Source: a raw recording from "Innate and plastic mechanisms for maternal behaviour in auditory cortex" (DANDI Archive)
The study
The authors image calcium in excitatory or inhibitory neurons of the auditory cortex of female mice while playing pure tones, pup distress calls, or calls morphed to be faster or slower. Virgin females can learn to retrieve pups while co-housed with a mother and litter; the study asks how much cortical sensitivity to calls is innate and how experience and oxytocin shape it.

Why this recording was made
NV25 was imaged at baseline and during co-housing, with retrieval tested every 12 hours. This session is 24 h before her first retrieval. Calls morphed in the interval between syllables were played; the session label includes 71b, listed as a prototypical call. Sound times are not stored. One grey panel shows in vivo two-photon imaging of a calcium indicator (type not recorded) in inhibitory neurons; cells brighten as calcium rises with firing. The clip lasts 59.14 s, 232 frames about 0.26 s apart (raw frames 274-507 of 1106). It has a 3-frame running mean (0.8 s), which blurs fast changes, light smoothing, fixed contrast and no correction for motion or bleaching. Scale is not recorded; the picture may be rotated or mirrored.

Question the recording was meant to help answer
Do inhibitory neurons change their calcium signal while tempo-morphed calls are played, and which cells, when and how similarly?

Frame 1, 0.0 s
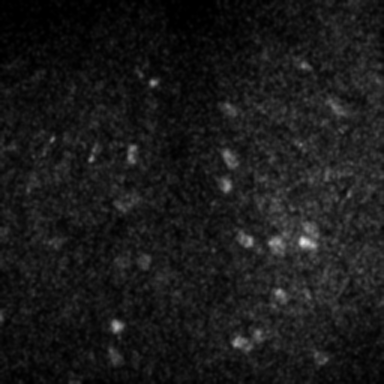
Sparse inhibitory interneurons in this virgin female's auditory cortex carry the calcium indicator, while the far more numerous excitatory neurons around them are unlabelled and form the dark space between. About twenty cell bodies stand out, scattered singly or in small groups, with a few thin streaks that are probably their dendrites or axons crossing the imaging plane. When such a cell fires, calcium enters through voltage-gated channels and binds the indicator, then is pumped out over hundreds of milliseconds or longer, so brightness follows recent spiking slowly. In other work, cortical interneurons are driven by thalamic and local excitatory input and release GABA, which shapes the timing and gain of their neighbours' responses. That makes them plausible players in tuning to the rhythm of pup calls, tested here with altered intervals between syllables a day before she first retrieves.

At this moment calcium signal is uneven across cells: one neuron in a close group of cells is clearly brightest, touching a dimmer neighbour, and several others are faint. This could reflect recent firing, but equally differences in indicator level, focal depth or resting calcium. One frame cannot separate these; only a rise and fall within the same cell will, and without sound times even that cannot be tied to a call.

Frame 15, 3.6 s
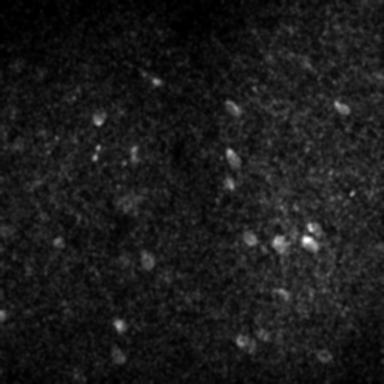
One interneuron, close to the paired bright points of a thin process, goes from undetectable to clearly visible. It is faint by about 1.3 s, then strengthens steadily and is still bright at 3.6 s. A rise over roughly two seconds could mean sustained or repeated spiking, with calcium entering faster than pumps and buffers clear it.

Brain movement is at least as good an explanation. The labelled cells have together shifted slightly sideways, and several change outline: one soma near the top of the field fades, another below the bright group thins to a crescent, and a small one sharpens. That is what a small change in depth would do, bringing different slices of each cell into focus. The bright pair and its row of neighbours only fluctuate, in no lasting common direction, so I see no evidence of a shared network response. If the new cell later dims while its neighbours keep their shape, firing becomes the more likely cause.

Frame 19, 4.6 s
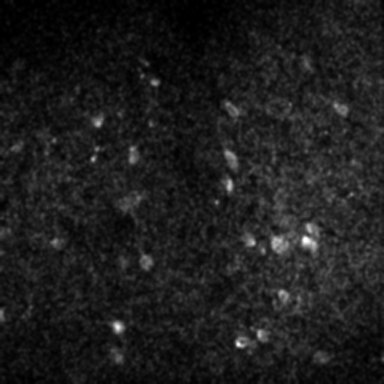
Calcium probably begins to rise in three interneurons near the bottom of the field, although the brain moves at the same time. From 3.6 to 4.6 s the isolated lower-left cell gains nearly half its signal and both cells of the lowest pair brighten, the right one more than twofold. The haze of fine processes also lifts by about a tenth on both sides of the field, so a shared excitatory drive could be opening calcium channels in several cells at once.

Movement still weakens this reading. Around 4.1 to 4.4 s the cells step together slightly sideways, the thin crescent below the bright group fills out into a rounded cell, and the left cell of the lowest pair resolves into a bright rim around a dark centre. Many calcium indicators are kept out of the nucleus, so a rim like this suggests the focal plane now cuts through the cell's middle. The brightest neuron and its neighbours change little. The interneuron that appeared earlier has not dimmed, so its cause is still undecided.

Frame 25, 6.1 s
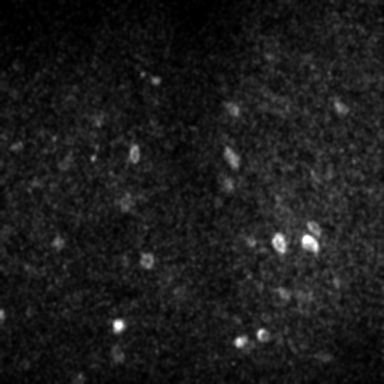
Calcium climbs in the isolated lower-left interneuron and the left cell of the lowest pair, the clearest activity so far. Between 4.4 and 5.6 s the isolated cell roughly doubles and the left cell of the pair nearly does, while the tissue's sideways position barely changes. A burst of spikes lasting about a second could do this. The left cell then loses about a quarter of its signal by 6.1 s as the isolated one stays high, so their outputs are not identical.

The focal plane also creeps in depth and then steps at about 5.6 to 6.1 s. The dimmer cell beside the bright group, the lower of two cells stacked near mid-field and the small one below the group fade, while three or four others become rims around dark centres. The interneuron that appeared earlier fades to less than half along with them, so its appearance probably reflected depth rather than firing. The two brightest interneurons strengthen and tighten with this step, which makes focus the likelier cause of their gain.

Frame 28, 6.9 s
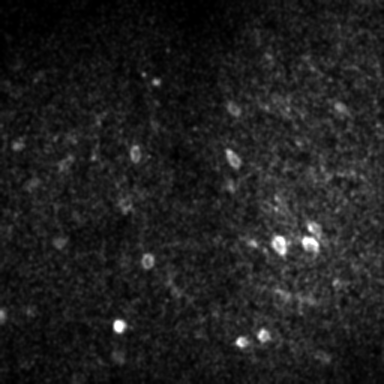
Calcium rises together in several interneurons and their fine processes, the first strong candidate for a shared response. From about 6.1 to 6.9 s the right cell of the lowest pair gains some 40 percent and the isolated lower-left cell more than a quarter, while the dimmer neuron touching the right bright cell and the small soma beside the pair also brighten. The haze of unresolved dendrites and axons across the right side of the field grows by about a quarter, but by under a tenth on the left, and thin beaded threads emerge above and below the bright group. Synaptic input and spikes both admit calcium into such processes, so a common excitatory drive to this region would fit.

Movement remains part of the picture, since the cells step slightly sideways, the neighbour brightens mainly on one side and a soma far to the left turns more diffuse. But the step is small, the structure around the cells changes little, and a haze that grows over so wide an area is hard to produce by a small change in depth alone. A decay with steady outlines would favour firing further.

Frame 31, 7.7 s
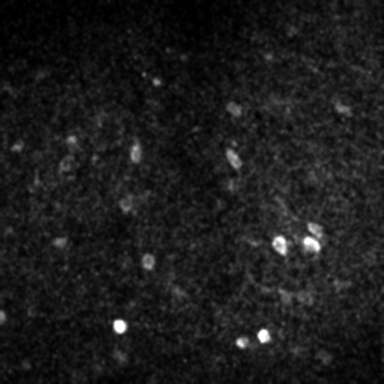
The right cell of the lowest pair fires most strongly here: its signal rises by about half from 6.9 to 7.7 s, and the isolated lower-left interneuron peaks at about 7.4 s. Surrounding structure stays much the same, so calcium entry explains these two better than a changing focal plane. Both now reach the brightest level the display can show, so their true peaks may be higher.

Elsewhere calcium is already clearing. The haze of fine processes on the right falls by about a fifth from 7.2 to 7.7 s, and the neighbour touching the right bright cell peaks at 7.2 s and then dims. The left cell of the lowest pair also falls from 7.2 s while its partner rises. The shared response suggested at 6.9 s is therefore supported, but staggered: processes and some somata decline while two cells reach their maximum.

Slight movement continues. The small soma beside the bright pair shrinks to a faint streak, and the beaded threads above the group give way to one oblique process, probably a dendrite entering the plane.

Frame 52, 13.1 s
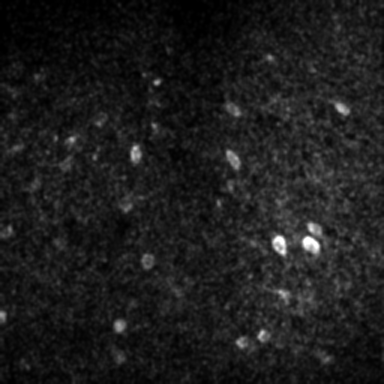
Three interneurons let calcium fall back after the firing near 7.5 s. From 7.7 to 13.1 s the isolated lower-left soma loses about two thirds of its signal and the right cell of the lowest pair about as much, each taking roughly four seconds to halve; the left cell of that pair falls by about a third. The isolated cell keeps its position and round outline throughout. This is slow for one brief burst with most indicators, so spiking probably tapered off while pumps cleared calcium. Uniform bleaching is unlikely, since the bright pair does not fade comparably.

Focal drift plays a smaller part. The right cell shows a crescent and then a rim as it dims, but the surrounding tissue keeps much the same structure. An elongated soma near the upper right brightens by about half from 10.0 to 11.0 s and stays high, which could be firing or focus, while a small soma far to the left fades. The haze on the right lifts again at about 13.1 s. The parallel declines fit shared input, but without sound times none can be tied to a call.

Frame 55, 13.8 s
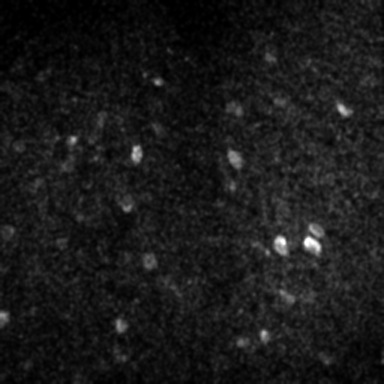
Calcium probably falls in the fine processes of these interneurons, although brain movement changes the cell bodies at the same time. The diffuse glow around the bright group, strongest at 13.1 s, weakens step by step to 13.8 s. If it comes from many unresolved dendrites and axons, their calcium may be clearing after shared input. Averaging over so many processes should make the glow less sensitive to small depth shifts than a single soma, but not immune.

The somata give no clean support for firing. They move slightly together, and many change form: the neighbour touching its bright partner dims into a rim, that partner becomes notched around a darker centre, and the elongated mid-field cell broadens as it fades. Within the lowest pair, the left cell dims while the right narrows without a matching loss, as a shifting slice would produce. The isolated lower-left soma loses its round outline too, but most of its fading came before this movement, so the case for calcium clearance there stands.

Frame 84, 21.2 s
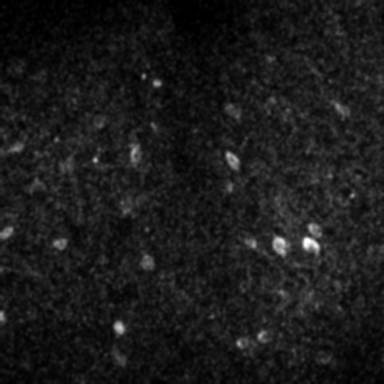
The right cell of the lowest pair probably fires alone here. Its signal nearly doubles from about 14.3 to 15.9 s and falls back below its starting level by 18.4 s, while its left partner and the isolated lower-left cell show no matching rise and the surrounding structure changes little. Two touching cells behaving so differently suggests separate inputs or different subtypes.

Other changes are slower and probably owe more to focus. One small soma far to the left disappears by 15.1 s, while another, lower on that side, emerges around 17.4 s and stays. The small soma beside the bright pair brightens more than twofold between 17.9 and 19.5 s and then fades, and a cell at the left edge emerges by 21.2 s; either could be firing or a shifting slice. Several cells end as rims around dark centres, as expected if the plane cuts through their nuclei.

The isolated soma brightens gradually from about 17.4 s, perhaps through renewed spiking. The right bright cell stays high, but it sits at the display's upper limit, so its steadiness says little about firing.

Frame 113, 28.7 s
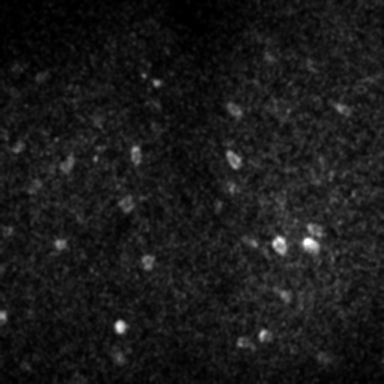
The isolated lower-left interneuron steps up to a high calcium signal: it about doubles between 22.0 and 23.6 s, then holds near that level through 28.7 s while staying compact and round. Sustained spiking could do this, with calcium entry balancing extrusion. Settling into better focus could contribute, but the stable outline favours firing. The cell shows no dark centre, so the plane may miss its nucleus, or the indicator may fill it, which in other work accompanies slower calcium signals (PMC9699699).

The right cell of the lowest pair also doubles, peaking about a second later at 24.6 s, and declines over the next four seconds, so the two may share input yet differ in how long they respond. Its left partner hardly changes. A soma in the left half gains signal by about 27 s, which could be firing or slow drift in depth, since others nearby take shape or fade. The bright pair stays high without a discrete rise, and a thin process briefly visible between its cells at 25.1 s is probably a neurite crossing the plane.

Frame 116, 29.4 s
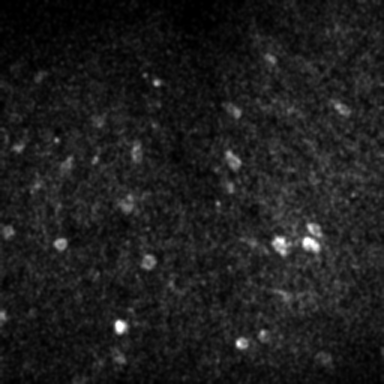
Several interneurons begin to take up calcium together, the best candidate yet for a shared response. Between 28.7 and 29.4 s the isolated lower-left cell gains about 40 percent, the left cell of the lowest pair rises two- to threefold, and the neighbour touching the right bright cell and two rimmed cells in the left half brighten too. The haze of fine processes in the left half also lifts by about a fifth. Such a broad rise in somata and neurites would fit common excitatory drive, and the surrounding structure changes little.

The response is selective. The right cell of the lowest pair dims over the same interval, so the two touching cells are driven differently, and the bright right cell stays high at the display's upper limit.

Focus still shifts a little: the soma below the bright group thins into an oblique streak, probably a dendrite, and the left bright cell becomes lobed. That could add to individual gains, but it would not easily raise haze across half the field. A later decay with outlines steady would favour firing further.

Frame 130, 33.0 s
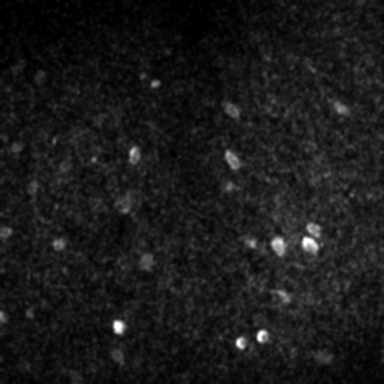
A shared calcium rise peaks, and then one interneuron fires separately. The isolated lower-left cell climbs to a maximum at about 30.2 s and the left cell of the lowest pair to nearly four times its level at 28.7 s. A soma in the left half and the neighbour touching the right bright cell peak by 29.7 s. The haze of fine processes over the left half peaks then too, roughly 30 percent above its usual level, while the right half's hardly moves, so the drive looks regional. By 32.5 s the left cell of the pair has lost about half and the isolated cell a third, as pumps would clear calcium.

The right cell of the lowest pair takes no part until 32.5 s, then more than doubles by 33.0 s, with a lit rim around a dark centre. So fast a rise suits a burst of spikes. Its left partner recovers by about half at the same time, so shared input to the pair is possible, while most somata elsewhere change little. Slow drift continues, since an elongated neuron and the small soma beside the bright pair sharpen by 32.5 s, but it does not account for either rise.

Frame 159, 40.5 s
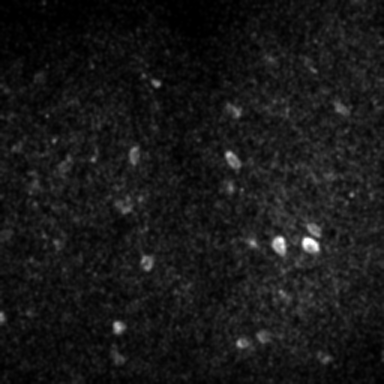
Calcium clears from three interneurons together, much as expected after a burst of spikes. The right cell of the lowest pair is brightest at about 33.5 s, has lost half its gain by about 34.8 s and most of it by 35.6 s. Its left partner and the isolated lower-left cell fall over the same interval, from about 34.3 s, so whatever drove all three probably eased at once.

A smaller joint rise follows. By about 36.9 to 37.9 s all three partly recover, along with the neighbour touching the right bright cell and the haze of fine processes, before they fade again by 40.5 s, when the right cell is a faint, diffuse profile. Shared synaptic drive fits this sequence, and the surrounding structure changes no more than usual.

Tissue moving in depth still adds to it, because the dim cell in the left half turns from a blur into a clear rim by 34.3 s and a far-left soma nearly disappears. The lower-left cell's long plateau has ended, probably mainly through reduced firing. The bright pair stays high, though partly at the display's upper limit.

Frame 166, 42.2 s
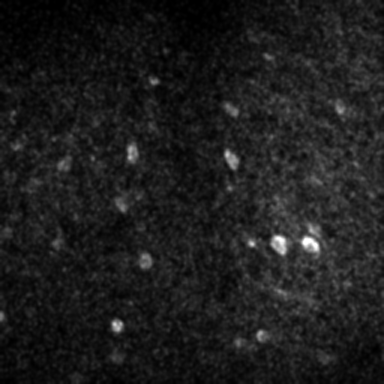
Calcium probably rises in the fine processes around the bright interneurons, in step with a movement of the brain. The diffuse signal there changes little to 41.5 s, then grows by about a third to 42.2 s, across the right half of the field but not the left, and a thin oblique thread, probably a neurite, emerges below the bright pair. A similar haze rose at 6.9 s with much less movement, so activity need not depend on motion. In other work, running raises spontaneous firing in auditory cortex, and motor cortex excites some of its interneurons (PMC8058405), so activity and motion may share a cause here; a change of depth alone could also reveal individual processes.

The somata do not respond together. The small one beside the pair dims to 41.0 s, then becomes a compact bright spot, while the touching neighbour loses its rim and a mid-field soma shrinks to a point. In the lowest pair, the left cell fades as the right sharpens and partly recovers. The isolated lower-left cell also recovers after a dip, so some firing may accompany the haze.

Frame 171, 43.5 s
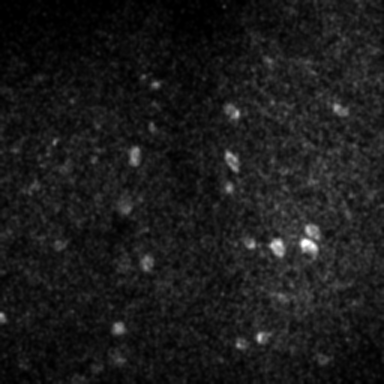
The glow around the bright interneurons peaks at about 42.8 s and fades by roughly a fifth to 43.5 s. Calcium clearing from many fine processes would fit that pace, but tissue movement probably explains most of the somatic changes. The thin thread below the bright pair shortens into a small patch by 42.8 s before dimming, so at least that process is shifting out of focus. The neighbour touching the right bright cell fills out into a rounded soma, while the bright cell itself opens a dark notch. The small soma beside the pair spreads from a point into a wider, fainter profile. Cells in the left and right halves also move slightly toward each other, which suggests the tissue is deforming rather than sliding as one sheet.

Both cells of the lowest pair regain some signal, the right one peaking near 42.8 s with the glow, and a small soma at mid-field brightens. Firing could contribute, yet the lower-left interneuron dims meanwhile, so no shared somatic response is evident.

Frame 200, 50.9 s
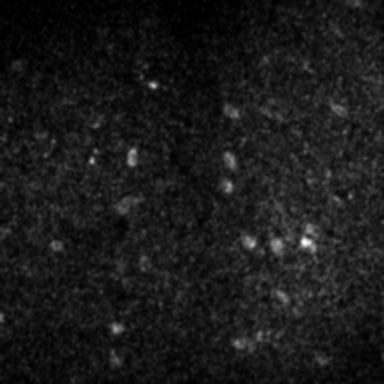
The cortex probably shifts quickly in depth at the end of this interval, carrying the bright interneurons partly out of focus. Both cells of the bright pair stay high through 49.7 s, then by 50.9 s the left loses much of its signal and the right shrinks to a compact spot, the pair's clearest joint fall so far. Reduced firing could contribute, but most cells step slightly sideways together, the touching neighbour breaks up and the elongated mid-field soma dims, while the small soma just below it brightens. The small soma beside the pair also fills out, from about 49.2 s. The pair is therefore not immune to focus, and its earlier steadiness was weak evidence against tissue movement.

Before that step, the lower-left interneuron brightens by 44.8 s, sags by about a fifth, and recovers by 49.2 to 49.7 s while staying round and compact, perhaps through renewed spiking; its dimming at 50.9 s coincides with the shift. The right cell of the lowest pair fades by 48.4 s, without a matching decline in the lower-left cell, so again no shared response is evident.

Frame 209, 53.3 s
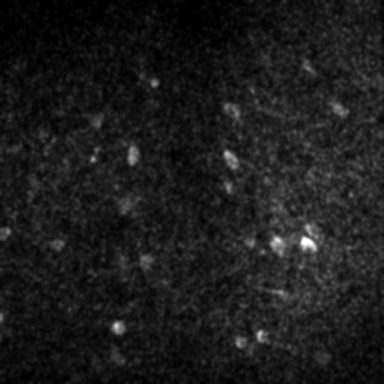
The cortex probably moves only part of the way back from the shift seen at 50.9 s. The right bright interneuron widens from a compact spot by 51.7 s and is brightest at 53.3 s, and the left one partly recovers, but neither regains its former level. Meanwhile the small soma beside them, which had filled out as they dimmed, fades to a faint remnant by about 52.5 s, and the lower of the two stacked mid-field cells dims too. Opposite reversals in adjacent cells fit a returning focal plane better than calcium clearance, so reduced firing looks less likely as the cause of the pair's earlier fall. The interneuron near the paired bright points, visible early in the movie, reappears, which suggests the plane now lies closer to where it was in the first seconds.

The isolated lower-left interneuron and the right cell of the lowest pair begin to brighten, reaching well above their level at 50.9 s by 53.3 s, and become compact. Renewed spiking probably contributes, but with the plane still moving, focus could explain part of it. The soma below the group thins to an oblique streak.

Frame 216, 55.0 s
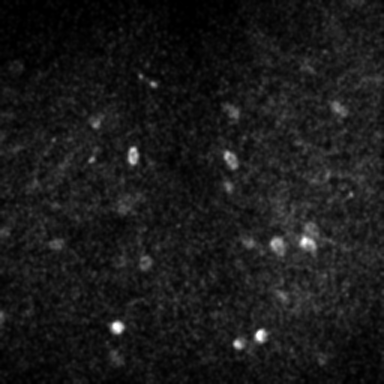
Three interneurons along the lower part of the field gain signal together: the isolated round cell and both cells of the lowest pair. From 53.3 s the left cell of the pair nearly doubles by about 54.3 s, while the right cell doubles and the isolated cell gains about 70 percent by 54.8 to 55.0 s. An oval interneuron in the left half, beside the paired bright points, also strengthens by nearly half. A shared excitatory drive could make them spike and take up calcium in parallel, the second broad joint rise after the one near 30 s, and the haze in the left half was slightly raised near 54 s.

Cortical movement remains a partial alternative. Over the same interval the streak below the bright group shortens into a small patch, the touching neighbour becomes a rim, and several mid-field and left-side somata gain clearer dark centres, while the right bright cell dims. The rising cells become compact, as better focus would make them, but their shapes stay much the same and the bright pair moves the opposite way, so focus alone is a weaker account.

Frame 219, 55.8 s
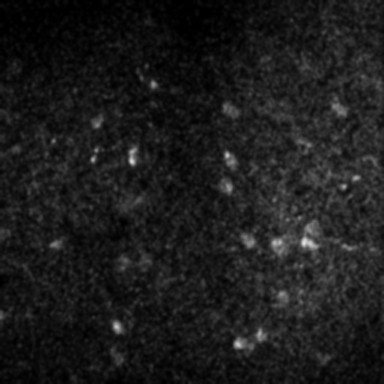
Cortical tissue probably slides to another depth again, cutting short what the three lower interneurons show of their calcium. The isolated cell and the right cell of the lowest pair lose more than half their signal between 55.0 and 55.6 s. That is faster than the multi-second declines these cells showed after earlier bursts, and both narrow, so focus rather than clearance probably dominates this fall. The pair's left cell barely falls and broadens instead. A fall caused by focus leaves the preceding rise open: it could still have been firing.

Other cells support a depth change: the patch below the bright group rounds into a soma, the lower of the stacked mid-field cells fills out as the upper fades, the oval cell in the left half dims by a third, and a rimmed cell near it breaks into two spots.

A thin process, probably a neurite, appears beside the right bright cell by 55.3 s. Its far part then sharpens while the part nearer the cell stays faint, as expected if the plane slides along an oblique branch, though local calcium entry could contribute.

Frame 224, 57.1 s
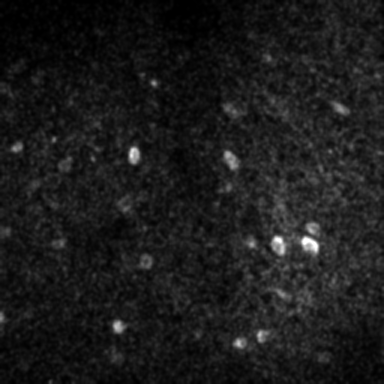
An oval interneuron in the left half, beside the paired bright points, begins a strong calcium rise. It gains more than half its signal between 56.1 and 57.1 s while keeping its outline, as a burst of spikes would produce. The isolated lower-left cell also regains about a third, but the left cell of the lowest pair dims slightly, so no broad shared somatic response is evident.

The cortex meanwhile moves to a depth closer to the one that held through most of the movie than to that at 53.3 s, bringing the bright pair through its middles. Both cells gain signal steadily from about 56.1 to 57.1 s, and each ends as a strong rim around a darker centre, as expected where the indicator is excluded from the nucleus. Joint spiking could add calcium, but the soma below them thins to an oblique streak and the lower stacked mid-field cell fades. Another ring emerges in the left half, and a far-left soma appears as others fade. The neurite beside the right bright cell disappears by about 56.6 s while that soma brightens, which favours a changing plane over calcium spreading through the whole neuron.

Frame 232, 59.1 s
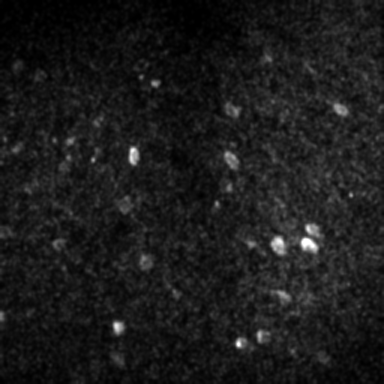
The oval interneuron in the left half, beside the paired bright points, fires strongly. Its signal climbs to a peak at about 58.1 s, more than twice its level at 56.1 s and above the display's limit, then falls by nearly a third by 59.1 s as pumps would clear calcium. Its outline stays oval, and nearby rimmed cells do not brighten with it, so a change of depth is a poor explanation. Its solitary timing suggests private input or a subtype with its own drive.

Other interneurons change little. The neighbour touching the right bright cell gains signal and is clearly brighter by 58.9 to 59.1 s, so modest spiking may be adding calcium, though its rim fills in unevenly. In the lowest pair, the left cell brightens as the right dims by 58.4 s and then broadens. The bright pair and the isolated cell stay high, and the haze above the pair weakens by 58.9 s.

Over the clip, several interneurons convincingly change calcium, sometimes in groups, as near 7 and 30 s, and sometimes alone, as here. None can be tied to a call without sound times.

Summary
Inhibitory interneurons in the auditory cortex probably receive thalamic and local excitatory input, as known from other work, and release GABA onto their neighbours. Their spikes admit calcium, which the indicator reports until pumps clear it. Two sources of change are mixed here. Brain movement shifts the focal plane, mainly in the first 6 s and from about 50 to 57 s, and it explains most of what the bright pair and the small soma beside it do. Part of the pair's apparent steadiness also comes from the display's upper limit.

Other cells change calcium on a largely stable plane. At moments when the surrounding tissue looks most alike, the isolated lower-left cell and the right cell of the lowest pair still differ as much as at any two moments, whereas the bright pair's differences roughly halve. The isolated cell and both cells of the lowest pair rise from about 4 to 8 s and decline by 13 s. The right cell rises alone near 16 s and sharply at 33 s. At 29 to 31 s the isolated cell, the left cell of the pair, and several left-half somata and neurites brighten together. The lower three rise again near 55 s, partly with focus, and an oval left-half cell rises alone to a peak at about 58 s.

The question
Yes for change, and not at all for the calls. At least four inhibitory neurons probably change their calcium signal: the isolated cell, both cells of the lowest pair, and the oval cell. Similarity is partial. Over the clip the isolated cell follows the left cell of the pair closely (correlation 0.73) and the right cell less (0.54), and the right cell takes no part in the rise at 29 to 31 s. In another recording from the same mouse and session type, with little sideways movement, the cells at the same places as the isolated and left cells again rise together (correlation 0.84), which supports shared input. Depth cannot be excluded for any single event; in other work, axial shifts during running lowered some signals while raising others (PMC7318612). Without sound times, no change can be assigned to a call, a syllable interval or spontaneous activity.

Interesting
1. The two adjacent interneurons of the lowest pair act differently: the right is brighter at 7.7 s and fires alone near 16 s, while the left joins the rise at 29 to 31 s without it. They could be different subtypes or receive different inputs. Confidence is moderate. Volumetric imaging with an inert second fluorophore, then subtype staining, would test it.

2. Haze from fine processes brightens regionally: by about 20 to 30 percent in the right half at 7.0 and 42.8 s, with less or no change on the left, and by about 15 to 35 percent in the left half near 30 s, with almost none on the right. Local excitation of many neurites would fit, and arousal or movement could contribute, since 42.8 s follows a fast shift but 30 s does not. Confidence in a calcium origin is moderate. Pupil, running and sound records, with motion-corrected imaging, would test the cause.

3. The lower-left soma looks filled, while several others are rims around dark centres. At its brightest, as at 7.7 and 29.4 s, the display limit would hide a dark centre, but it lacks a clear one at dimmer times too. The indicator may have entered its nucleus, which in other work accompanies slower calcium signals (PMC9699699), or blur or the plane may hide the nucleus. Confidence is low. A depth stack, a nuclear stain and evoked decay times would decide.

